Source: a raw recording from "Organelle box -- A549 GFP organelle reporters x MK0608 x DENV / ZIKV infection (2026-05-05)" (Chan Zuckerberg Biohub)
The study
Live A549 human lung adenocarcinoma cells, each well carrying one GFP organelle marker and one mCherry virus reporter, are filmed with or without dengue or Zika virus, and with the antiviral MK-0608 or its solvent DMSO. Wells with this marker are uninfected with DMSO, uninfected with 30 µM MK-0608, or Zika-infected with DMSO.

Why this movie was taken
It is one of 16 fields of well E2, the uninfected DMSO (vehicle) control, and was not picked for any event. Top left: GFP-SEC61B (endoplasmic reticulum), maximum projection that may not span the whole cell depth. Top right: label-free phase, one plane. Bottom left: mCherry pAL17, a Zika translocation sensor; from general knowledge, such sensors are anchored in the endoplasmic reticulum and enter the nucleus when cut by the viral protease. Bottom right: merge, GFP green, mCherry magenta. Spinning-disk confocal, 0.353 µm per pixel. Only 4 frames, at 0, 6, 12 and 18 h after the first, so cells may move, divide or detach unseen between frames. Fluorescence is reduced in size, with gamma 0.7 and fixed contrast; bright parts can saturate. Bleaching, drift and focus are uncorrected.

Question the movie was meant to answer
Without virus or drug, how do the cells, the SEC61B marker and the sensor's location look over 18 h, as a baseline for the other wells?

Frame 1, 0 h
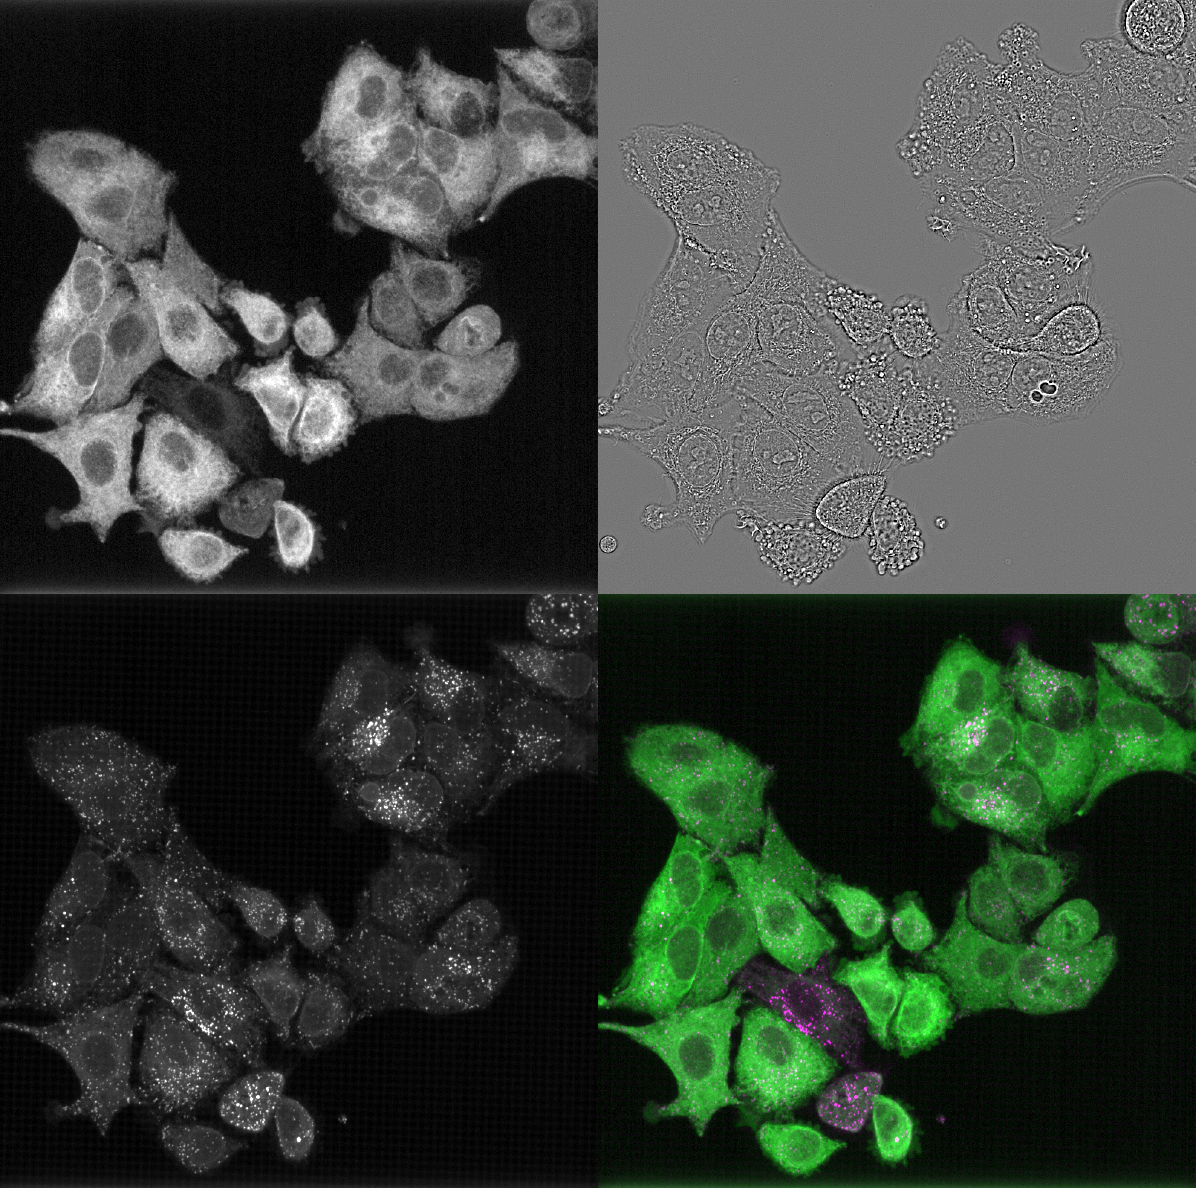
These A549 cells, a lung adenocarcinoma line, grow as flat epithelial islands that touch at a few points, with bare substrate over about half the field. GFP-SEC61B, a subunit of the ER's protein-import channel, marks the membrane network where Zika translates its polyprotein and builds replication sites. The pAL17 sensor is presumably tethered to that membrane until viral NS2B-NS3 protease cuts it and frees mCherry to enter the nucleus, as in a published ER-anchored flavivirus reporter [PMC9640912]. With no virus or drug here, the well tests how stable ER and sensor are on their own.

The ER looks intact in most cells: SEC61B fills the cytoplasm, rims many nuclei and is weaker over nuclear interiors. The sensor forms a dim haze that also rims some nuclei, as an ER-anchored protein should, plus many bright puncta, often clustered beside the nucleus. Since SEC61B does not form matching spots, these are probably lysosomes, where mCherry stays fluorescent [PMC3931630], or aggregates. No nucleus stands out, but most carry haze at about 0.8 of the level in the surrounding cytoplasm; out-of-focus cytoplasm or some free mCherry could explain it. Expression varies: one spread and one rounded cell have little SEC61B but abundant sensor, so the two reporters vary independently.

Several cells are compact with knobbly, blebbed margins and dense SEC61B, and a few are smooth and rounded. In two of the round cells the ER surrounds a central clearing without a clear nuclear rim, which suggests mitosis. Stress or incomplete spreading could explain the knobbly ones; Zika cannot be the cause.

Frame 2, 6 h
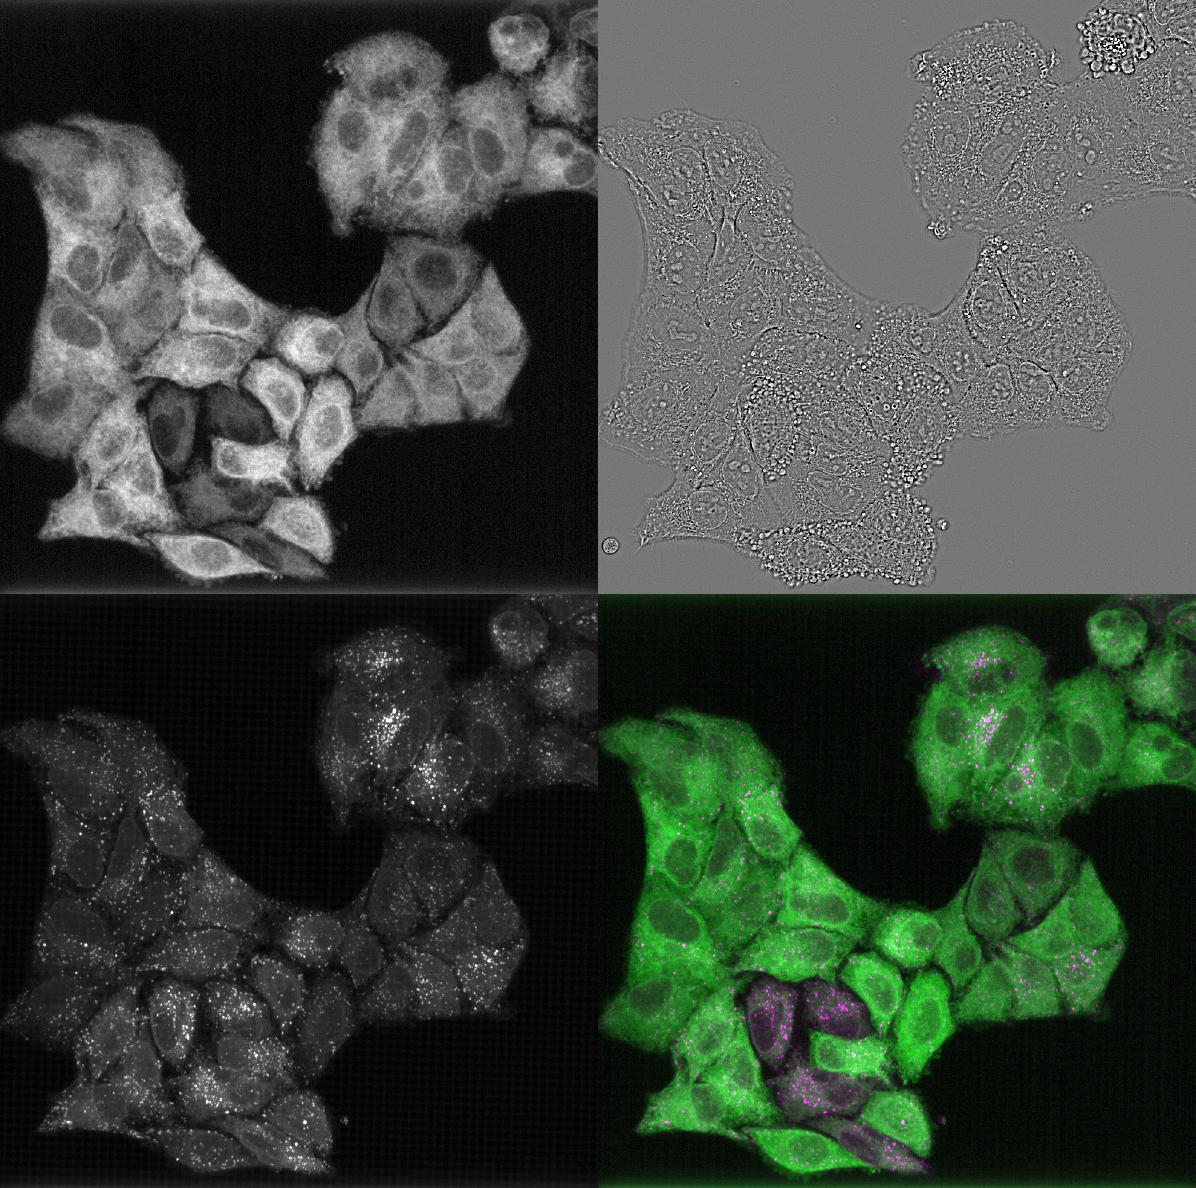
The uninfected cells are proliferating and knitting their islands together. Cell cover has risen from about 51% to 58% of the field, and the lower field has become one nearly continuous sheet with more, often smaller nuclei. Division is the best explanation: the smooth, rounded cell beside the right-hand cluster is gone, and about six flat cells stand where it and two spread neighbours were. Likewise, the low-SEC61B spread cell and the dim rounded cell have given way to four low-SEC61B, sensor-rich cells, as if daughters inherited their parents' expression. With 6 h unseen, these lineages are inferred, and migration may contribute.

The compact, SEC61B-dense cells mostly persist, broader and in contact with neighbours though still knobbly, which weakens the case for lethal stress. At the upper right, a heavily blebbed round cell lies near where a smooth round one was, and is probably the same cell. SEC61B and sensor now outline two rounded nuclear profiles inside it, which favours exit from mitosis over early death.

SEC61B still fills the cytoplasm and rims nuclei. The sensor remains hazy and punctate, with dense juxtanuclear clusters in the upper island. Haze over nuclei stays a little below that of the cytoplasm in most cells, as before, so growth and probable division have not produced a false cleavage signal.

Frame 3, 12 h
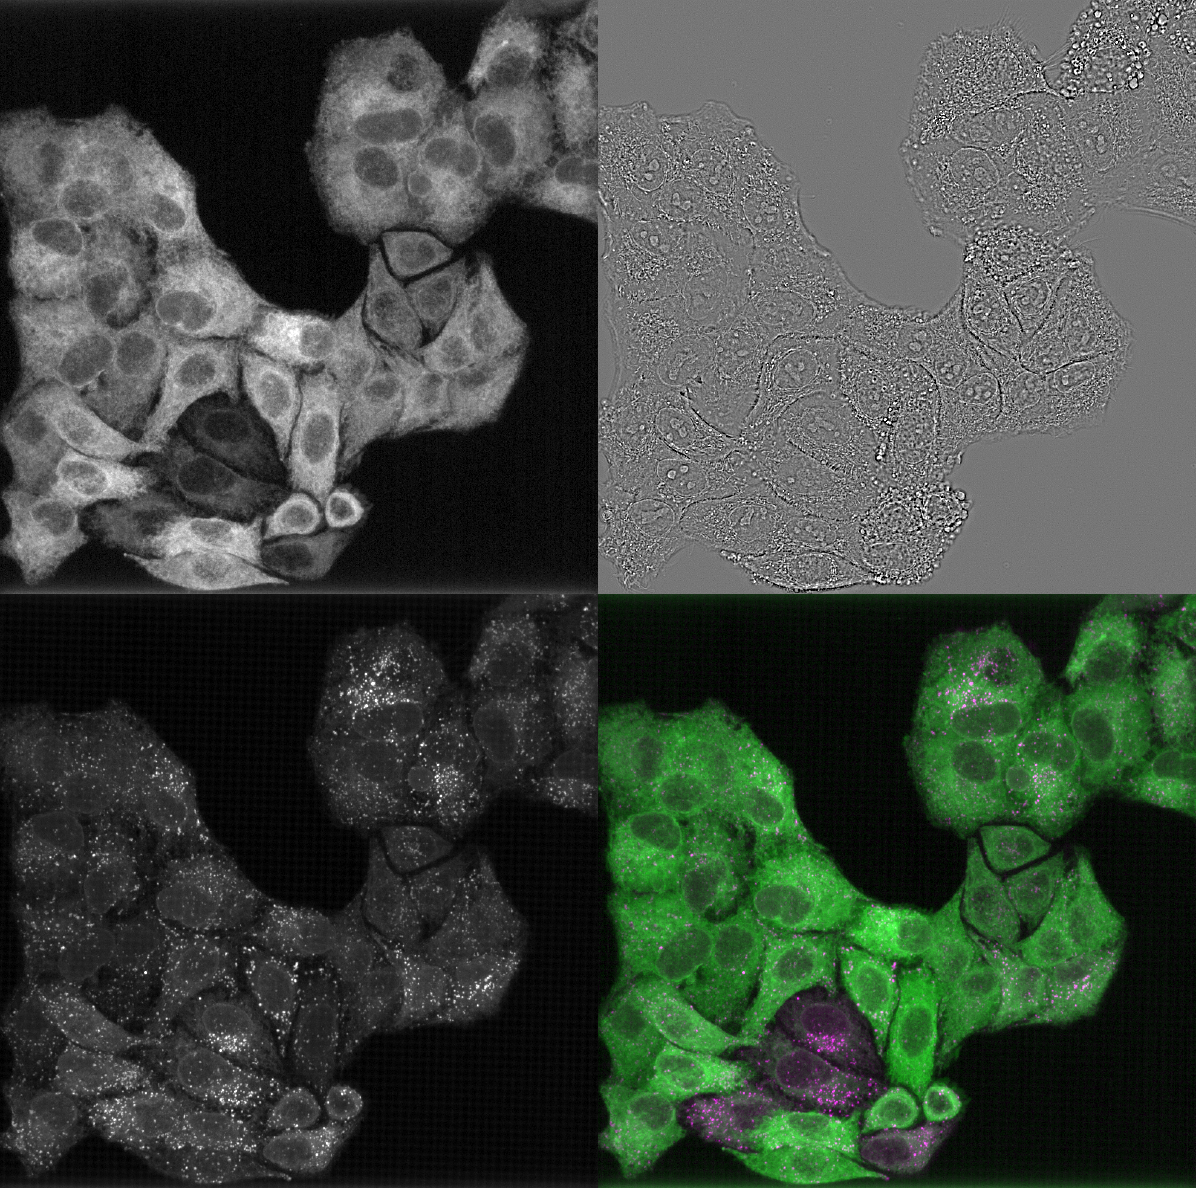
The uninfected cells are still spreading and apparently dividing. The lower sheet has pushed onto bare substrate at its left margin, and the knobbly cells at its centre have elongated, with smoother SEC61B margins and fewer blebs, so that state looks at least partly reversible. The heavily blebbed round cell at the upper right has spread and shows one clear nucleus, though phase still shows blebs along its edges; surviving in this state argues against early death.

Division is likely in the dim pair of the right-hand cluster, now three small cells of similar SEC61B level; the uppermost is strongly blebbed and sits against the upper island. At the lower edge, two small rounded SEC61B-dense cells sit where one stood; they may be daughters, but the smaller could be detaching or dying. Blebbing is prominent in these probable newborn cells, so it may partly reflect incomplete respreading after mitosis. The low-SEC61B, sensor-rich cells remain four and have spread and shifted, so their weak ER label persists.

In the upper island, a small extra nuclear body beside a lobed nucleus has been present since the first frame. It is up to about half as wide as a neighbouring nucleus, so it is more likely a micronucleus with one or more chromosomes, or a separate lobe, than a small fragment. The ER still rims nuclei. The sensor stays hazy and punctate, with nuclear haze still about 0.8 of the cytoplasmic level and no convincing translocation.

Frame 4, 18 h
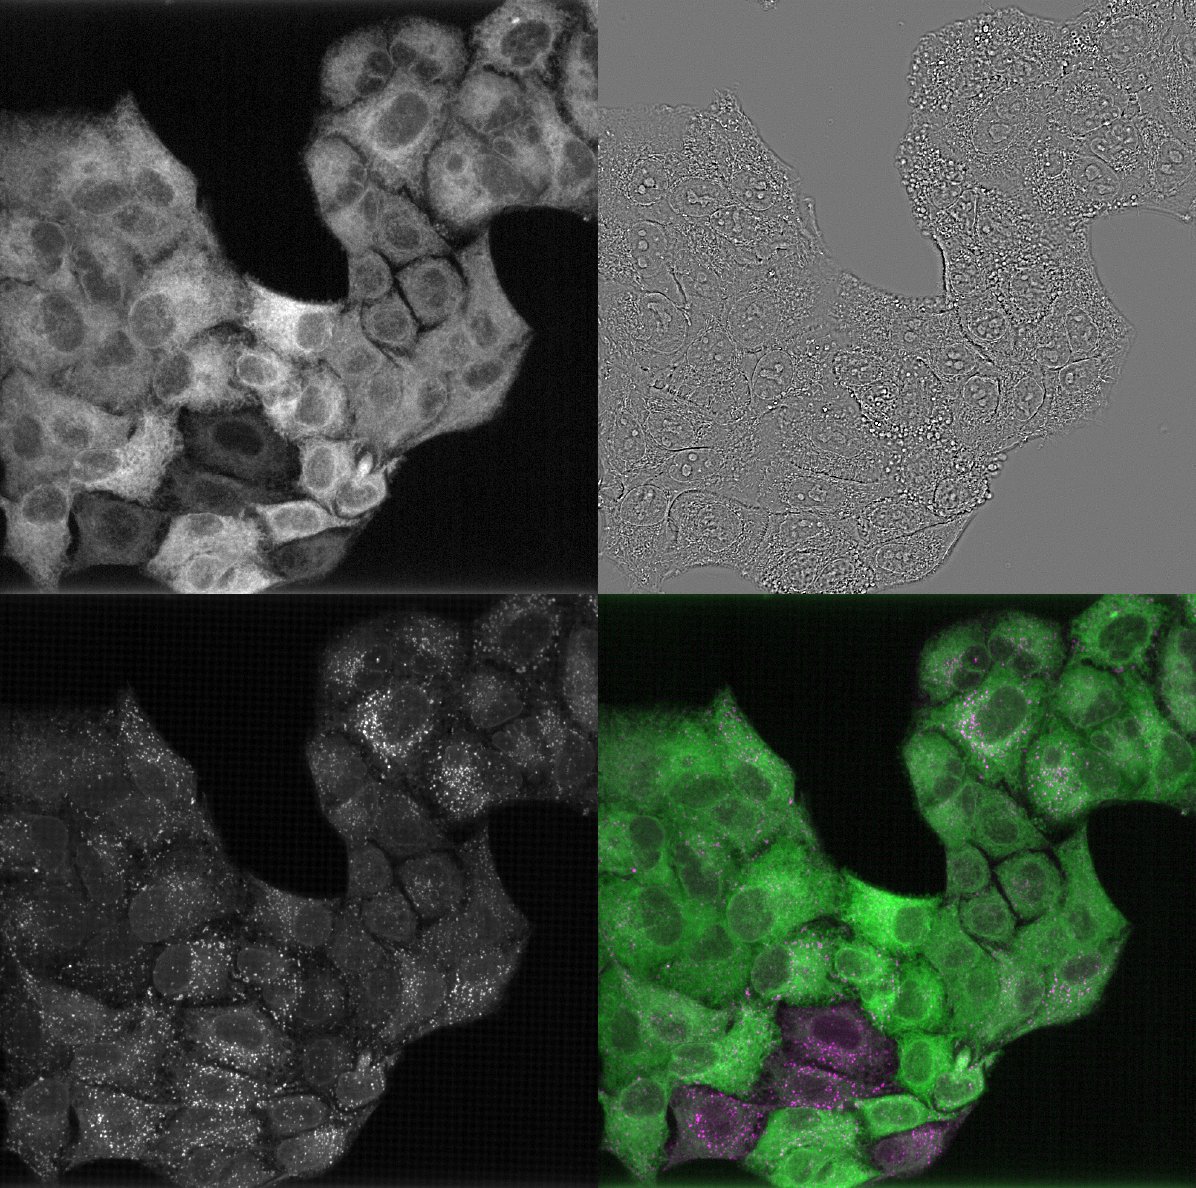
The uninfected cells are packing into a more continuous epithelium that covers about 69% of the field. The upper island and the right-hand cluster, which had touched from the start, are now joined by a broader bridge of smaller cells. Division of the broad cells at the island's lower edge probably contributed, with cells moving into the gap, but the 6 h step hides the lineage. Blebs are conspicuous on cells of this bridge, and again at the lower margin of the central SEC61B-dense cells, so blebbing recurs rather than simply fading as cells spread.

The two small rounded cells at the lower edge appear to have respread as flatter cells with clear nuclei, which favours recent daughters over the detachment or death I left open. One may now carry a dense protrusion bright in both SEC61B and sensor, perhaps a retracting or folded margin. Four low-SEC61B, sensor-rich cells remain. A small nuclear body still lies beside a larger nucleus in the upper island, probably the same micronucleus. At the island's top, two similar cells facing each other across a shared border stand where one broad cell was, so they are probably daughters. Their nuclei are lobed or in several parts; faulty division could explain this, but so could lobed nuclei seen in projection.

SEC61B still fills the cytoplasm and rims nuclei. The sensor remains hazy and punctate; nearly every nucleus carries haze at about 0.8 of the cytoplasmic level, but none stands out, so this is the baseline for judging infected wells.

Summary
These A549 cells form epithelial islands by spreading, migrating and dividing. GFP-SEC61B marks the ER, and the pAL17 sensor should stay anchored there unless viral protease frees its mCherry to enter the nucleus. At 0 h the islands touched at a few points but left about half the field bare, and several cells were compact, knobbly or rounded. By 6 h the lower field was nearly continuous, with more nuclei. Division best explains this, although no division was followed through and entry from outside the field may contribute; two rounded cells at 0 h may have been in mitosis. By 12 h the central knobbly cells had elongated with smoother margins and the upper, blebbed round cell had spread, still blebbing. By 18 h smaller, blebbed cells formed a broader bridge between the upper island and the right-hand cluster, and cells covered about 69% of the field. The two rounded cells seen at the lower edge at 12 h had apparently respread by then. Throughout, the ER filled the cytoplasm and rimmed nuclei, while the sensor stayed hazy and punctate. No widespread death appeared, though isolated losses between frames cannot be excluded.

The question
The movie answers partly. All four frames show the baseline: growing cells, a continuous SEC61B signal without obvious ER collapse or large juxtanuclear ER masses, and a sensor that is hazy and punctate. Sensor haze is not excluded from nuclei: its median level there was 0.8 to 0.9 of that in surrounding cytoplasm at every time, without a rise. In one Zika field the same ratio was also about 0.8 at first, but by 18 h most nuclei measured were two or more times brighter than their cytoplasm, and dense SEC61B masses sat beside or over many nuclei. The baseline is therefore a nucleus no brighter than its cytoplasm, rather than an empty one. Low-level background cleavage or overlying cytoplasm remains unresolved. Mean SEC61B brightness over cells fell by about 14% here and 12% in a second vehicle field; spreading, bleaching or focus could cause this, so a similar fall in other wells need not be viral. Knobbly margins, rounding and irregular nuclei also occur here, so none of them alone would indicate infection. Ratios from raw data, pooled across the 16 fields, would set the threshold. Vehicle wells alone cannot show whether DMSO itself has an effect, and 6 h gaps hide division and brief changes.

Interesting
1. Bright sensor puncta persist in all frames without matching SEC61B spots, often clustered beside nuclei. Lysosomal mCherry, which resists acid and proteases [PMC3931630], or aggregates could explain them, and would mean that part of the sensor is not available at the ER. Their presence is certain; their identity is a guess. Co-stain for LAMP1 and block lysosomal acidification or autophagy.

2. Two low-SEC61B, sensor-rich cells at 0 h became four by 6 h, and four remained at 18 h. Heritable low transgene expression, such as silencing or low copy number, is likely; a sparse ER is less so. Lineage is inferred. Image every 10 minutes and stain endogenous SEC61B and calnexin.

3. A small nuclear body, about two-fifths to half the width of neighbouring nuclei, is present beside a larger nucleus in the upper island in all four frames, and two probable daughter cells there have multi-part nuclei at 18 h. Missegregation is plausible, with moderate confidence; lobed nuclei could look similar in projection. Use H2B imaging in z-stacks with lamin and centromere staining, comparing reporter cells with parental A549.

